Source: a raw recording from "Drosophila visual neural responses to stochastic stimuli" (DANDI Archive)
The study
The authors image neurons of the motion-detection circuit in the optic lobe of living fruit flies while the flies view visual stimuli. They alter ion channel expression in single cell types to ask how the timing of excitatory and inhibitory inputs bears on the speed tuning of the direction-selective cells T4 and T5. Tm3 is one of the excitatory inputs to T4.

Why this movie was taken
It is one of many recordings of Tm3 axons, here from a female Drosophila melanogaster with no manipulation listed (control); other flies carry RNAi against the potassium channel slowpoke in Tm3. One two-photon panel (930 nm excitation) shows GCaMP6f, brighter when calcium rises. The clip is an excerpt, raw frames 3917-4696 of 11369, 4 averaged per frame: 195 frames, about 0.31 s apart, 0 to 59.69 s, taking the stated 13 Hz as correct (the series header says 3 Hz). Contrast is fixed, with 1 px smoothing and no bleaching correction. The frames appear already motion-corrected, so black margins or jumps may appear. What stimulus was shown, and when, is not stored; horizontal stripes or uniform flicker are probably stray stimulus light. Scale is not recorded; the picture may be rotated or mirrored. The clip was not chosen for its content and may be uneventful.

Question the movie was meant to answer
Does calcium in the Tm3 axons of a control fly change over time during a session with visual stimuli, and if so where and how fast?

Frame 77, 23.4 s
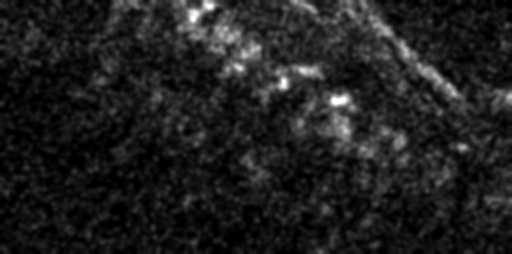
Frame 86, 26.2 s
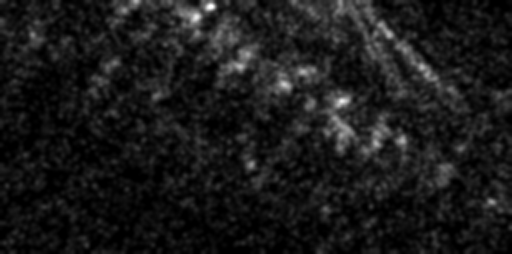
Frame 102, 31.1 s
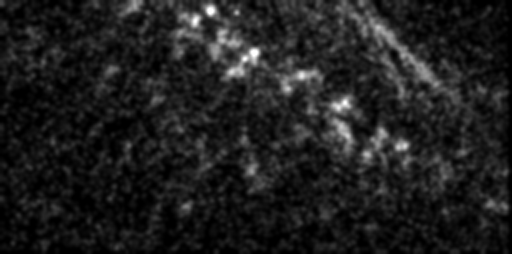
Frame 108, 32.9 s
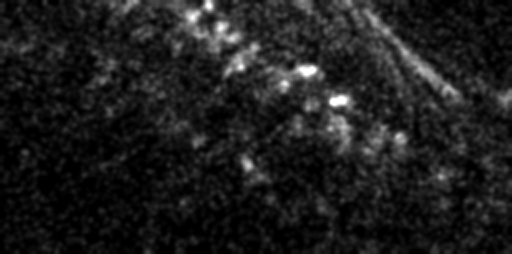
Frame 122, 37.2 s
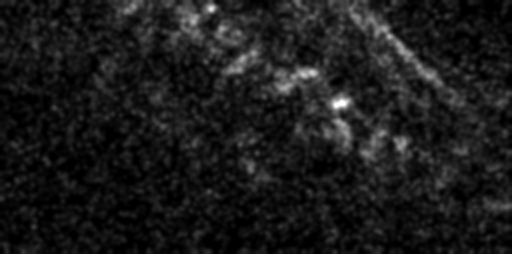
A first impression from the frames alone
Activity passes between neighbouring Tm3 clusters within one active phase. At 32.3-33.8 s the next cluster and mid-band varicosity are bright while the upper cluster stays moderate or low. At 34.5-34.8 s the upper cluster jumps to 75-79% above rest while the next cluster is declining. Opposite changes in neighbours cannot come from a shared gain or light change. Different receptive fields seeing a spatially structured ON stimulus is the simplest inference, but suppression from the surround or between columns would also make neighbours trade off.

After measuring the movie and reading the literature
Neighbouring motion-input axons briefly change brightness oppositely
Once in a minute, two neighbouring clumps of fly visual axon endings clearly changed brightness in opposite directions for about a second, but otherwise they mostly rose together, so separate views of a patterned stimulus probably explain it, although the stimulus was not stored and this could not be tested.

The stimulus was not stored, so receptive fields could not be mapped and no response could be tied to what the fly saw. The cause below is inferred; the opposite change is seen, once, in one of six active phases of one control fly.

Tm3 axon terminals form retinotopic columns and excite T4 (established knowledge). In frames 108-112 the upper cluster stood 37% above rest and its neighbour 103%; in 113-114 they stood at 83% and 56%. These changes are about eight and five noise units and appear in all sub-spots of both clusters. Image shift predicts at most +0.11 and -0.01, similarity across the switch is normal, and display clipping would hide rather than create the neighbour's fall. Averaging four raw frames and 1 px smoothing blur time and space but cannot by themselves make neighbours move oppositely; they do limit timing to 0.3 s and could fold fast stimulus flicker into slower fluctuations. The one-minute excerpt limits the count, and the event was picked by eye.

Activity did not pass along the band: the upper cluster was already 60% up, dipped, and pulsed again while the other decayed over about 2 s.

Do neighbours trade off? Mostly not. The pair correlates at about 0.6, and its residuals after removing shared activity at 0.08 (null -0.33 to 0.31); implanted coupling of 0.2-0.3 would have shown, 0.1 would not. Over six movies, 4 of 157 pairs within 45 px are significantly negative, as chance predicts, and 113 positive.

Several results point the other way. The upper cluster and mid-band varicosity have a weak negative residual (-0.22 with shift removed; null -0.17 to 0.17), which mostly persists without this phase; it is one of eight pairs tried. The upper cluster's dip is significant. Within this phase the pair's residuals correlate at -0.59, although about 8% of shifted windows go as low as -0.49, and 6-12% of surrogates match the step. Within 70 px, 19 of 335 pairs are negative where about 8 are expected; 12 come from one movie, falling to 3 without its strongest local event.

I favour partly independent, receptive-field-specific responses (about 70%) over surround or lateral suppression (about 18%). Both properties are already described for Tm3 terminals (PMC10256145), so little is left as new beyond one unaligned example. The source paper could not be opened.

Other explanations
1. Lateral or surround suppression (about 18%). For: U dips (z -5.9) while N and M are high, and U-M residuals are weakly but significantly negative even with shift removed. Surround suppression is known in Tm3 (PMC10256145). Against: U-N residual is not negative; implanted mutual coupling of 0.2 or 0.3 would give -0.30 or -0.47, though 0.1 (-0.11) would be missed; nearby pairs are mostly positive. Needs stimulus control; not run.

2. Axial or lateral movement (about 5%). For: y shift changes by -2.1 px between the periods; the full regression predicts +0.11 for U. Against: observed +0.45 and -0.47; quiet-frame regression predicts -0.03 and -0.02; image similarity across the switch 0.912 is normal (typical 0.887-0.913), whereas the displaced field in other3 gives 0.727. There is no z-stack, so small tilts remain possible.

3. Noise or selection (about 5%). Against: z 7.9 and -5.1, repeated in sub-spots. For: chosen by eye; 6-12% of surrogates match it.

4. Shared gain or light change: excluded as sole cause by the opposite signs.

5. Travelling activity along the band: not supported; U was active first and peak order is not monotonic.

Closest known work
Nearest: PMC10256145 (passages opened). GCaMP6f imaging of single Tm3 and Mi1 axon terminals in medulla M10, receptive fields located by noise, responses to a centre step reduced by a dynamic surround. Same: cell type, compartment, indicator; shows both local receptive fields and surround suppression. Differs: known stimulus, and no comparison of simultaneous neighbours in what I read. What is left as new: only one unaligned example of neighbours diverging, which either known property would predict.

PMC5435463 (passages opened): connectome; Tm3 cells sit variably at the column periphery with wide collaterals. Anatomical only.

PMC13211874 (passages opened): Mi1 receptive fields; C2 proposed to set inhibitory surrounds. Other cells.

PMC6823504 (passages opened): about 13 Hz imaging of Mi1 under full-field stochastic light. Other cell, no spatial pattern.

PMC8371135 (passages opened): T5 inputs, Tm9 centre-surround. Other pathway.

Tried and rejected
Tried and not supported: negative U-N residuals (r 0.08; implants of 0.2-0.3 give -0.30 to -0.47); a general negative relation between near pairs (4 of 157 within 45 px); propagation along the band; movement; clipping (it would hide, not create, N's fall). Not rejected: the weak negative U-M residual. Negative residuals between distant ROIs in other2, other3, other4 and other6 were not taken as suppression, since removing a common signal from regionally grouped responses produces them. Not runnable: stimulus alignment, receptive-field mapping, raw-rate traces.

